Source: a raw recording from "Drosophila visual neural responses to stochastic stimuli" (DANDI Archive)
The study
The authors altered ion channel expression in single cell types of the Drosophila motion-detection circuit to ask how input timing sets the speed tuning of motion detection. T4 (light edges) and T5 (dark edges) are direction-selective cells; T4 receives excitation from Mi1 and Tm3 and inhibition from Mi4 and CT1.

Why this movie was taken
It is one of many recordings, not chosen for what it shows, and may be uneventful. By its label (T4T5_GC6f_Mi1) it is a genetic control: Mi1 driver, no manipulation. The optic lobe of a living female fly was imaged by two-photon (930 nm); T4 and T5 carry GCaMP6f, brighter as calcium rises. Left: fluorescence, fixed contrast. Right: dF/F against each pixel's 25th percentile in this clip, -38.2% (black) to +374.5% (white), dim pixels damped. Clip: 0 to 59.69 s, 195 frames, each averaging 4 raw frames (about 0.31 s at the stated 13 Hz; a header says 3 Hz, taken as an error), raw frames 1-780 of 11199. Scale not recorded. Visual stimuli were used, but their timing here is not stored. Stripes or uniform flicker are probably stray stimulus light; motion correction can leave jumps and black margins (7 raw frames moved back). 1 px smoothing; bleaching uncorrected.

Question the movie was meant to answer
Does fluorescence in T4/T5 neurons change during the clip, and if so where, when and how strongly?

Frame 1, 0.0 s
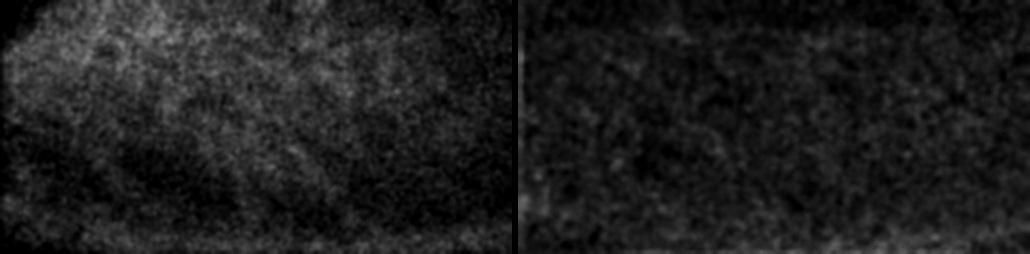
T4 and T5 neurons are the first direction-selective cells in the fly's motion pathway, and here they appear to be near their resting calcium level. GCaMP6f fills a broad, dim, grainy band of neuropil, separated by a darker gap from a fainter strip. This is probably the mesh of fine T4/T5 processes, perhaps their axon terminals in the lobula plate, but single cells cannot be resolved. In dF/F almost everything sits close to each pixel's own baseline, with no compact hot spot. The slight elevation along the lower margin is as likely to be stray light or edge motion as calcium.

From other work, each T4 dendrite compares inputs from neighbouring points in the visual field: fast cholinergic excitation from Mi1 and Tm3, and slower GABAergic inhibition from Mi4 and CT1. T5 makes a similar comparison for dark edges. Motion in the preferred direction depolarizes the cell and opens voltage-gated calcium channels; motion the opposite way is suppressed. Terminals sort into four lobula plate layers by preferred direction, so a moving stimulus should light only some of them.

This fly carries the Mi1 driver without a channel manipulation, so its responses should show input timing, and hence speed tuning, in the unaltered circuit.

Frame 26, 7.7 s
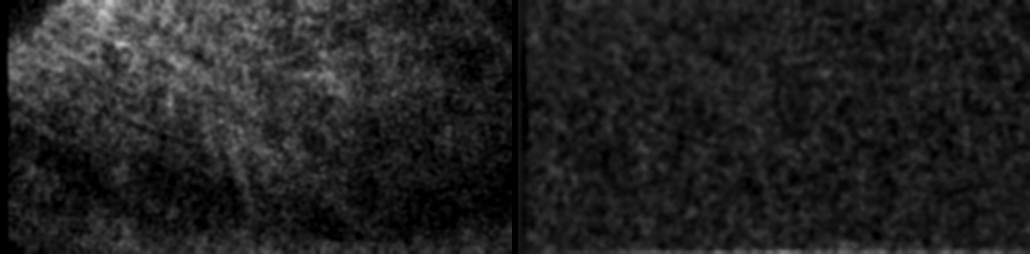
Some T4/T5 processes brighten briefly and then return to baseline. By 1.2 s, thin oblique strands stand out from the neuropil and cross the darker gap toward the fainter strip; along one of them dF/F averages about 40% at 1.5–1.8 s. It then fades in place over the next few seconds, and a weak streak in the neuropil at 4.9–5.2 s is barely above noise. By 7.7 s dF/F is flat again.

This is probably a weak calcium rise in a subset of cells, with GCaMP6f decay and calcium clearance shaping the fall. A small dark area in the neuropil serves as a landmark and moves by only about 1% of the field's width, so movement is a poor explanation for most of it, although the first frame is dimmer and blurrier and a small settling of focus is not excluded. Other control flies in this dataset also brighten within their first second. That points to a shared trigger, such as stimulus onset or the start of scanning, but does not say which.

The strands suggest bundled T4/T5 fibres, perhaps axons linking neuropils, so the earlier reading of a terminal mesh alone was too narrow.

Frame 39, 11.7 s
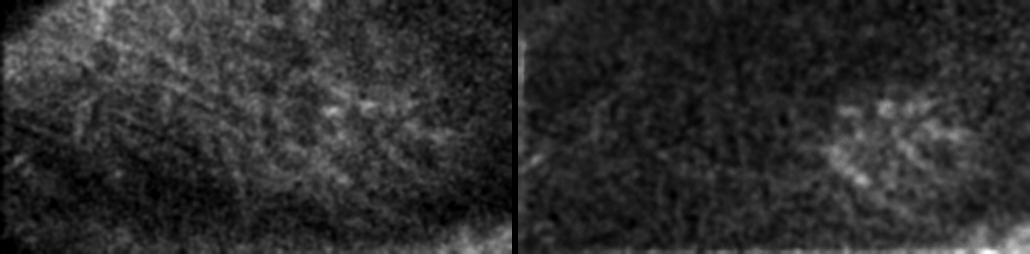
A local group of T4/T5 processes has just been driven together, the clearest calcium rise so far. The dim end of the neuropil stays near baseline through 11.1 s, stirs at 11.4 s and averages about 85% dF/F at 11.7 s, while most of the remaining neuropil stays flat. Inside the patch the rise is clustered in small spots and short strands, suggesting separate boutons or dendritic branches rather than a uniform glow.

T4/T5 arbors are retinotopic, so a confined patch could mean that one part of the visual field was stimulated. The nearest part of the strip across the dark gap rises in the same frame, to about 90%. T4 cells have their dendrites in medulla layer 10 and their terminals in the lobula plate (PMC6797552), so the two places may be matching points in two maps, although this frame alone cannot prove it.

Weaker rises of about 30% came earlier, around 9–10.5 s, in steep segments at the upper edge and an oblique patch at the outer side. Other control flies also become active between about 8 and 13 s of their clips, which favours a shared visual stimulus over movement of this animal. If an edge is crossing the visual field, neighbouring columns should follow.

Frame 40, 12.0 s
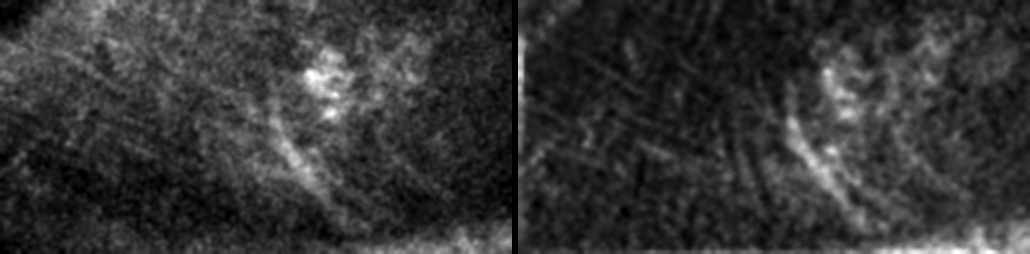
Excitation is passing to neighbouring T4/T5 columns. Within 0.3 s a tight bouton-like cluster beside the patch jumps from about 15% to 105% dF/F, and a long, smooth oblique fibre from 35% to 140%, both bright in raw fluorescence too. The patch has barely begun to fade on average (85% to 78%), though its spots are less distinct. The active part of the strip across the gap moves the same way in the same step. An edge crossing the visual field would do this in two retinotopic maps at once, so this strengthens my 11.7 s reading.

The fibre runs between the active cluster and the strip, as T4 axons or cell-body fibres would if they link medulla and lobula plate, though continuity is not shown.

GCaMP6f signals fall at roughly 1–5 per second near 20 °C (PMC5138832), so a site can still glow while the next one lights. Faint paired bright and dark strands far from the patch come from a sideways offset of the whole image, about 1% of its width. Once that is allowed for, the inactive tissue looks as it did before, which argues against a new imaging plane.

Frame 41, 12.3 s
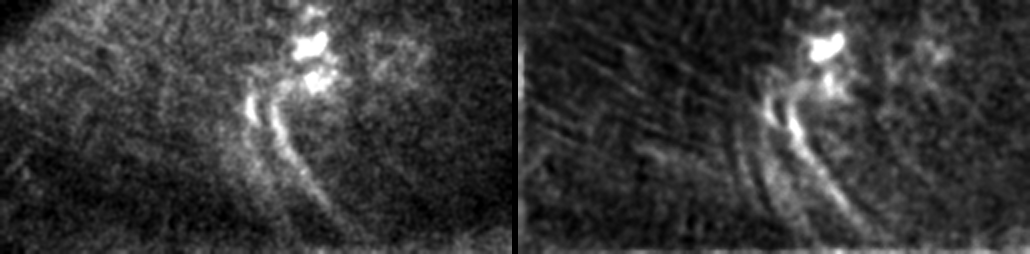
The travelling excitation now reaches a strongly responding group of T4/T5 processes. The cluster resolves into two compact bodies, the larger saturating in dF/F, while most of the surrounding neuropil stays near baseline. So restricted a change argues against stray light.

The oblique fibre peaks at about 155%, curving at its upper end toward the cluster, and a second, roughly parallel fibre joins it on the side toward which the activity is advancing. Each fibre probably serves its own column or small group of columns, so the bundle lights one member after another. The bright bodies could be large terminals, tight groups of terminals or even cell bodies. A faint stretch bridges most of the gap between fibre and bodies, though a projection cannot prove they belong to the same cells.

The far corner of the strip drops from about 140% to 55% in the same step, as expected once the edge has left that part of the map. The patch of 11.7 s keeps dimming in place, to about 50%. Both fade where they are rather than sliding away, which fits calcium clearance better than tissue movement.

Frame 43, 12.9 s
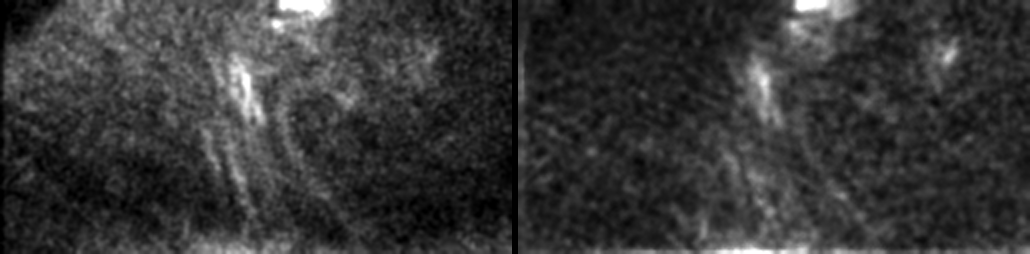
The T4/T5 sites that stood out at 12.3 s pass their peak while their neighbours take over. The bright bodies reach the strongest response so far at 12.6 s, about 260% dF/F averaged over their area, then fall to 155% by 12.9 s as several lobes dim toward the field's upper edge. The curved fibre stays nearly in place while fading from 155% to 115% to 50%, and the strands on the advancing side strengthen. In the strip, the active site has moved inward to its middle, which rises from under 30% to about 115%.

This is a sequence of local transients, each lasting under a second, rather than one calcium wave spreading inside a cell. Successive columns driven by a moving edge are the simplest explanation, with GCaMP6f decay and calcium clearance setting the trailing side. Because bodies and fibre peak about one frame apart, they may not belong to exactly the same cells.

A small, separate spot behind the moving front stays near 100% as its surroundings quieten, so a few processes respond longer than the rest.

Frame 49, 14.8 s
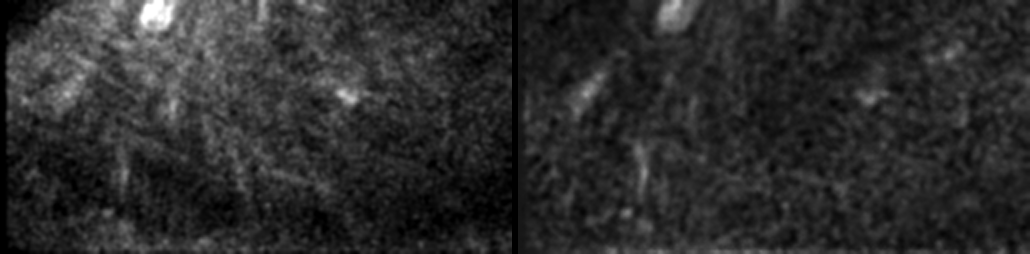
The T4/T5 response completes its sweep, with fibre after fibre lighting in order. New segments dominate from 13.2 to 13.8 s on the advancing side of those before them, then thin out by 14.5 s. Between 11.7 and 13.5 s the active site in the strip crosses about three fifths of the imaged width, peaking near 200% in its outer part, and activity in the neuropil moves the same way. Such matched progress in two separated compartments is what a retinotopic sweep predicts. It also explains the changing outlines, because each column has its own neurites.

One short fibre in the gap shows the time course well: it rises to about 195% at 13.8 s, then falls smoothly to 90% by 14.8 s without moving. The separate spot declines more slowly, from about 105% at 13.5 s to 55%.

At 14.8 s the last places to respond are a bright body at the upper edge, perhaps a group of terminals or a soma, and an oblique patch at the outer side. The image itself is offset sideways by 1–2% at most, far too little to carry activity across the field.

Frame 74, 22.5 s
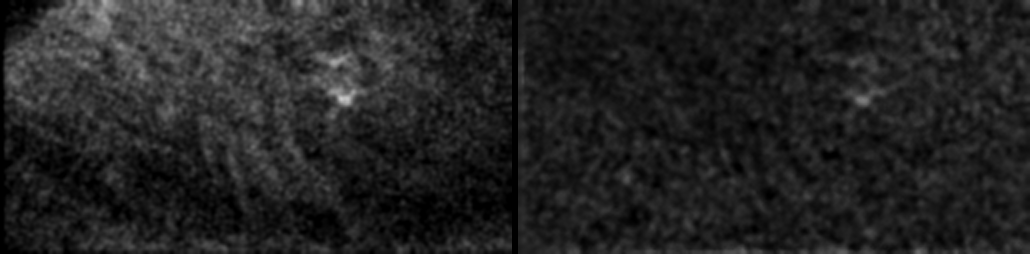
Most T4/T5 processes are back near baseline now that the sweep of 11.7–14.8 s has passed. The bright body at the upper edge and the patches beside it dim where they are and are gone by 16.0 s, as calcium clearance predicts. The strands crossing the gap remain visible in fluorescence but weak in dF/F, so seeing them does not by itself mean activity.

A few scattered processes then respond together. The spot, which sits where the cluster lit at 12.0 s, rises from about 30% to nearly 80% dF/F at 17.8–18.2 s. A second spot farther toward the dim end, a short segment in the mid-neuropil and a strand in the gap all peak within half a second of it, at roughly 55–80%, and are back to about 30–45% by 19.1 s. Brief depolarization shared by a few cells would do this while the surrounding neuropil stays flat; what drove it is not recorded.

The curved strand in the gap rises once more at 20.0 s, to about 45%. The spot flickers weakly until 22.5 s, so its small terminals or branches may be repeatedly driven.

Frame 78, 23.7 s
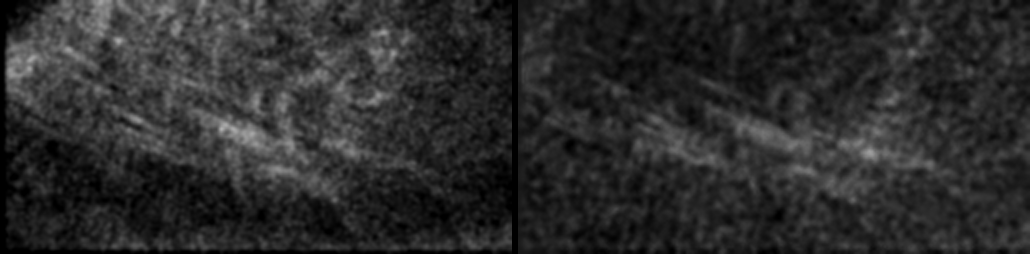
A second, differently oriented set of T4/T5 neurites becomes active. Two thin segments light along the neuropil's edge at 23.4 s, and by 23.7 s many roughly parallel streaks span the neuropil and its border, raising dF/F there to about 65–75%. They lie at a shallower angle than the strands crossing the gap, which are hard to see beside them, and loop-like outlines appear near the isolated spot.

The strip across the gap, so prominent during the first sweep, does not join in. A population with processes elsewhere is therefore responding. T4 and T5 prefer light and dark edges respectively (PMC5582866) and take different routes: T4 fibres run between medulla and lobula plate, T5 fibres between lobula and lobula plate (PMC6797552). The shallow set may be T5.

Two observations in other control flies fit. They too respond at about 22–25 s, and in some the diffuse background, probably stray stimulus light, rises between about 8 and 13 s and falls between about 20 and 25 s. A light edge may have passed first and a dark edge now. The isolated spot had already faded by 23.1 s, before this response.

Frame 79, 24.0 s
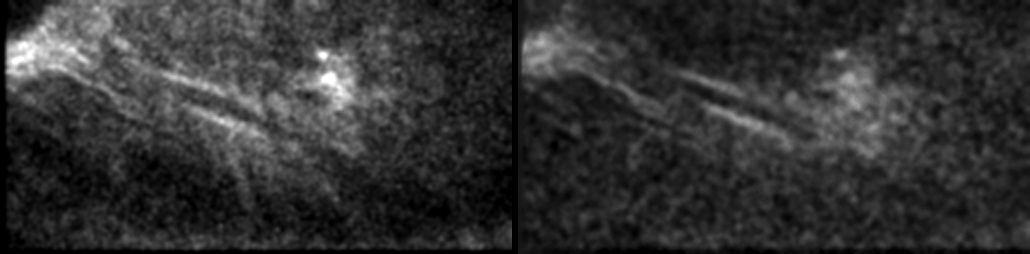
The shallow T4/T5 neurites and the places they connect are now active together. The many streaks of 23.7 s give way to a few smooth fibres: two parallel segments with a dark gap between them, and a long curved fibre that runs along the neuropil edge into a lobed mass at its outer end. Such smooth outlines suggest real neurites that converge there.

The lobed mass jumps from about 25% to 110% dF/F in this 0.3 s, its raw fluorescence rising with it, so this is a strong calcium response rather than bright resting label. It barely changed during the first sweep, when the strip across the gap was active. If the shallow fibres are T5, the mass could be the first lobula layer, where T5 dendrites lie (PMC6797552).

At the same time the compact cluster rises from about 20% to 125%, at the place that also lit at 12.0 s. A region recruited by both sets of fibres would fit the lobula plate, where T4 and T5 terminals meet, although the same pixels need not mean the same cells. The strip remains quiet.

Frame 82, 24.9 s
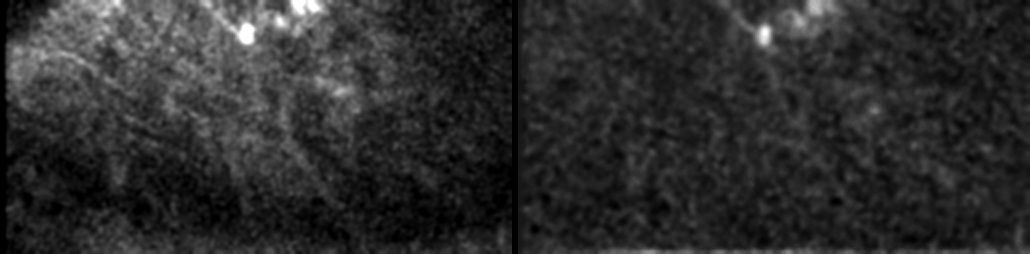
The second T4/T5 response sweeps toward the upper edge and is nearly over. The paired fibres of 24.0 s give way to a broader, steeper band at 24.3 s, then a single thin fibre at 24.6 s, and are essentially gone by 24.9 s. Active sites follow one another across the fibres rather than along them, as they would if an edge stepped through neighbouring columns.

The lobed mass decays in place, from 110% to 75%, 50% and 35% dF/F, halving in a little over half a second. That is a plausible rate for GCaMP6f once input stops. The compact cluster joins into two lobes and peaks at about 135% at 24.3 s, then falls to 70% and 35% as bright bodies nearer the upper edge rise, so the response is handed on.

One of those bodies climbs through 135% at 24.6 s to about 180% at 24.9 s, with a thin process reaching it: perhaps a large terminal, or a soma with its neurite. Most remaining neuropil is already near baseline. The whole episode lasts about 1.5 s.

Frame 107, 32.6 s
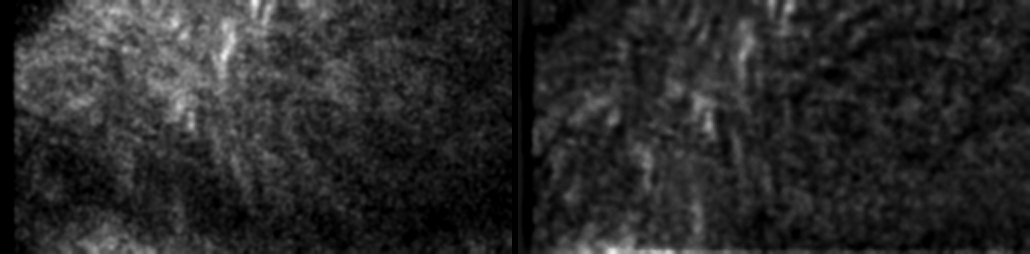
The T4/T5 tissue settles to near-baseline calcium, and a new sweep begins at 32.6 s. The bright body and its thin process are gone by 26.2 s, having faded smoothly where they were. The gap-crossing strands stay visible in fluorescence at 30.2 s while dF/F is almost flat, so much of their brightness is resting label.

During this calmer stretch a patch at the neuropil's upper edge is raised to about 50–55% from 27.7 to 29.2 s, with a weaker rise in the oblique patch at its outer side. Both are low at 30.2 s. Both then rise again more strongly, the upper patch to about 90% at 31.7 s and the oblique patch to 75% at 32.0 s.

By 32.6 s steep segments light beside them and the outer part of the strip reaches about 70%. These outer places were the last to respond at 13.5–14.8 s. Now they come first, as if an edge were entering from the opposite side. Other control flies also respond around 32–35 s. A sideways offset of the whole image, under 2% of its width, adds paired bright and dark streaks but cannot account for the order.

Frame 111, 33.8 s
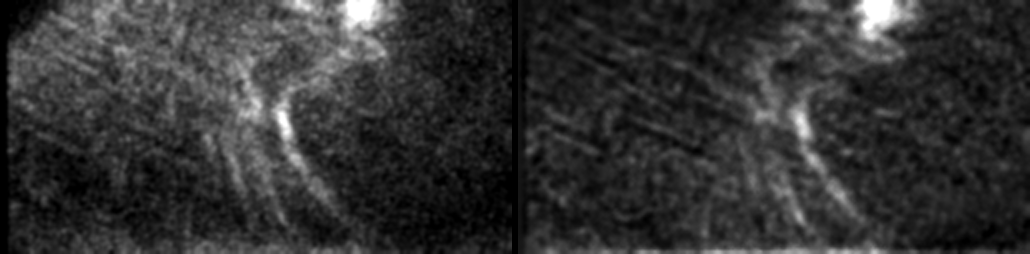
The T4/T5 response now runs back across the neuropil, opposite to the sweep of 11.7–14.8 s. The steep segments of 32.6 s sharpen and multiply through 33.2 s, while the strip's activity moves from its outer part to its middle. By 33.8 s the hooked fibre beside the neuropil has given way to a sharply bent one descending into the gap, at about 110% dF/F, where the curved fibre lit at 12.0–12.6 s. The same bundle is therefore recruited again, in reverse order.

T4 cells come in four subtypes preferring four directions, each ending in its own lobula plate layer (PMC5582866). Opposite sweeps should excite different subtypes, whose fibres may be too closely bundled to separate here.

A very bright body enters at the upper edge at 33.5 s and enlarges by 33.8 s, with a fainter stretch running from the bend toward it. It could be a group of terminals or a soma with its neurite; body and fibre rise together, but continuity remains unproven. Faint shallow streaks across the quiet outer neuropil have little net dF/F and probably come from a small image offset.

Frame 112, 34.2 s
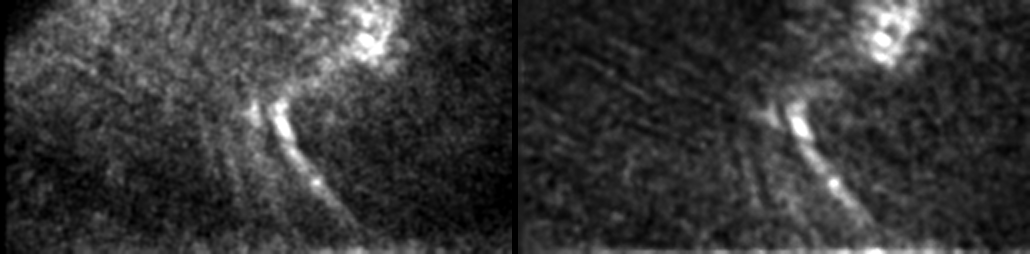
The reverse sweep reaches the T4/T5 processes that respond most strongly, and their signal now resolves into parts. Within 0.3 s the solid mass of 33.8 s becomes a cluster of bright lobes around a dark centre, averaging about 220% dF/F. A bright rim around a dark core could be a soma, because GCaMP6f is largely kept out of nuclei. Packed terminals are more likely, however: in other control flies similar lobed clusters light at successive places across the neuropil, as retinotopic terminals would.

The curved fibre stays nearly in place and rises further, from about 110% to 145%, while the loop beneath the body disappears and neighbouring strands on the trailing side thin. A small bead-like spot lower down its shaft may be a varicosity or a small cluster of calcium.

A dim band still links its bend toward the cluster in fluorescence but is weak in dF/F. That is consistent with fibre and lobed cluster belonging to the same columns, perhaps as T4 axons and their terminals, but it does not show it. The far end of the strip is only just beginning to rise.

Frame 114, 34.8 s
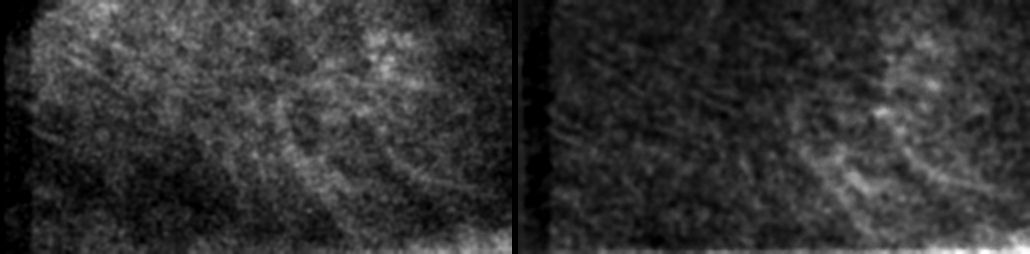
The T4/T5 sweep moves on toward the dim end, and the brightest structures fall behind its front. At 34.5 s the lobed cluster opens into a lacy network with several dark centres, probably packed terminals surrounding unlabelled profiles, although small cell bodies remain possible. Its dF/F falls from about 220% to 140%, then 55% at 34.8 s.

The curved fibre holds near 150% at 34.5 s, losing its bead as it broadens, and drops to 65% by 34.8 s. Finer strands appear beside it, along with a second, roughly parallel fibre on the advancing side, which persists as it dims. This is the handover seen from 12.0 to 12.6 s, run backwards.

The corner of the strip jumps to about 125% at 34.5 s. It was the strip's first part to respond in the first sweep and is now the last, so its brightening is a response and not edge motion. A black margin at 34.5 s shows that the stored image was shifted, probably because the motion correction followed the bright cluster. The inactive neuropil looks unchanged once that shift is allowed for.

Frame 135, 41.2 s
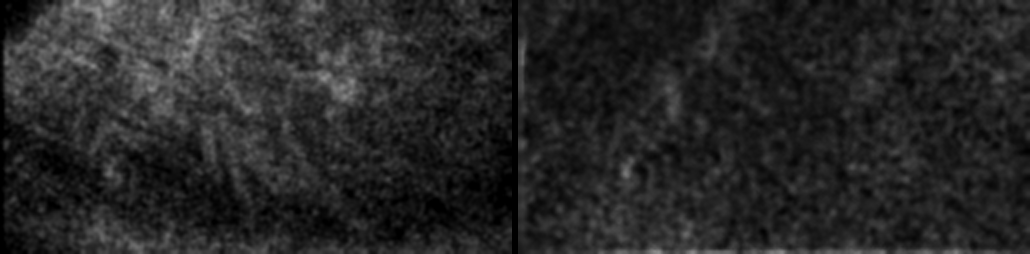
The sweep ends, but T4/T5 processes toward the dim end stay active for several seconds. A short, thick fibre segment and a ring of spots with a dark centre are still bright at 35.7 s. That part of the neuropil averages about 75% dF/F then and declines gradually to 20% by 39.1 s, and the nearby corner of the strip holds 50–80% until 37.5 s. Earlier transients halved in about half a second, so this slow decline points to continued drive rather than GCaMP6f decay alone.

A lobed cluster, at the place that lit at 12.0, 18 and 24 s, rises from about 30% at 35.1 s to 115% at 36.9 s, falls to roughly 55% by 37.8 s and 30% by 39.7 s, and rises once more to about 60% at 40.0–40.6 s. It keeps its place throughout. Terminals responding repeatedly would do this, and its brightness at 39.1 s and 40.0 s is partly calcium, not only resting label.

The gap-crossing strands return without a clear dF/F rise. By 41.2 s the cluster is near 25%, and a small curl in the gap is beginning to brighten.

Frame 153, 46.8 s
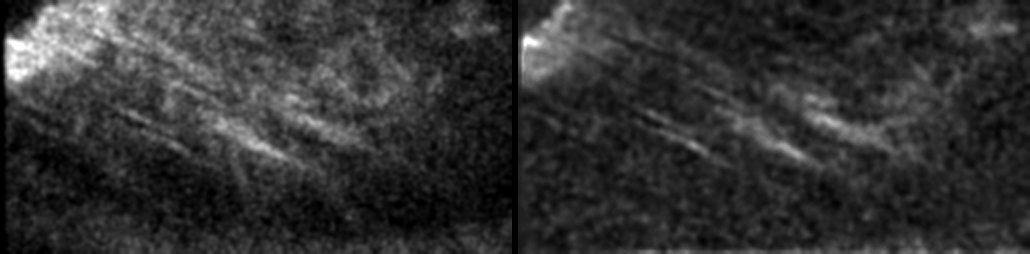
The T4/T5 tissue stays near resting calcium for several seconds, then the shallow fibre set responds again. From 42.2 to 44.9 s most dF/F is flat, and the lobed cluster stays visible in fluorescence until about 43 s, so it also carries resting label. The strand in the gap where the curl appeared peaks near 50% at 41.5 s, dims by 42.2 s, rises to nearly 60% at 43.1–43.4 s and is down again by 44.0 s, probably repeated local calcium in one small group of fibres.

At 45.5–45.8 s a bright thin fibre ends in a spot at the upper edge, at almost 80%. Shallow parallel fibres and a broad curved band follow at 46.5–46.8 s, at about 65–80%, and the lobed mass at the neuropil's outer edge climbs to about 140%.

These are the places that responded at 23.4–24.9 s, but the upper edge, last then, is first now. The strip stays quiet again. If these are T5 fibres, a dark edge is probably crossing in the opposite direction. Other control flies respond at about 45–49 s too, and in some the background light falls at this time.

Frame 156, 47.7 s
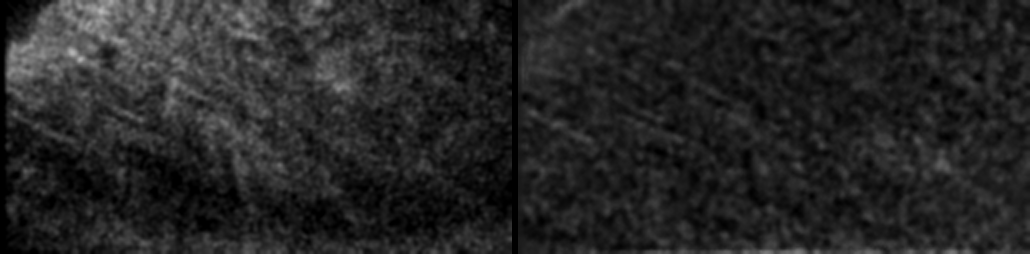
The second dark-edge-like response passes, and most T4/T5 processes return to near baseline within about a second. The curved band of 46.8 s falls from about 80% dF/F to 35% at 47.1 s and under 20% at 47.4 s, while the patch farther toward the gap peaks at 47.1 s, at about 55%. The activity thus moves from the upper edge toward the gap, the reverse of its course at 23.7–24.9 s. Fragments at 47.4 s are almost gone by 47.7 s. As these neurites fade, the steeper gap-crossing strands are easier to see, with little dF/F, so their brightness is mainly resting label.

The bright mass at the outer edge decays in place, from about 140% to 90%, 60% and 30%, leaving two spots through 47.4 s. It halved at a similar rate after 24.0 s, as expected if the same dendrites or terminals had been driven again and calcium was being cleared. Densely labelled tissue leaving the plane would not repeat this time course at the same place, and the inactive neuropil around it does not change.

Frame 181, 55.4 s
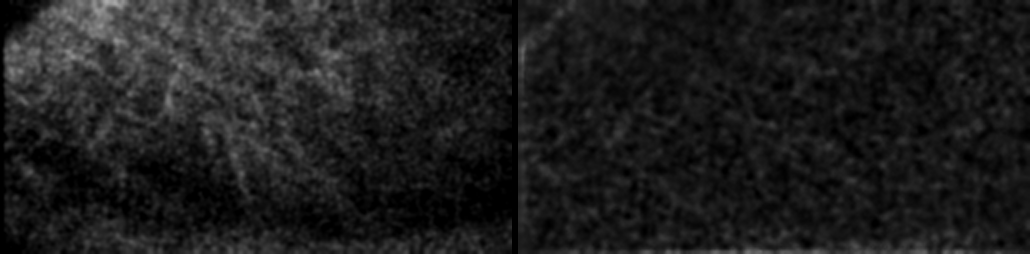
Most T4/T5 processes stay near resting calcium between responses. A small round dark area in the neuropil, perhaps a trachea or an unlabelled cell, keeps its place throughout, showing that the tissue drifts only slightly.

The mass at the outer edge does not go fully quiet: it holds about 30–45% dF/F until 49.5 s and then subsides. One short oblique neurite segment, with fainter parallel ones nearby, rises to about 35% at 48.9 s, is near 15% at 50.2 s and is flat by about 51 s. Both lie among the shallow fibres that responded at 46.5–47.1 s, so a small after-response in the same population is likely. A decline over one to two seconds fits weak depolarization followed by calcium clearance, although slow refocusing cannot be ruled out for so small a change.

A bead-like stretch beside the dark area is brightest in fluorescence at 50.2 s but weak in dF/F, suggesting mostly resting label. By 55.4 s a fine curved strand has appeared at the neuropil edge and steep gap-crossing strands are clearer, without clear dF/F: slight drift, not activity.

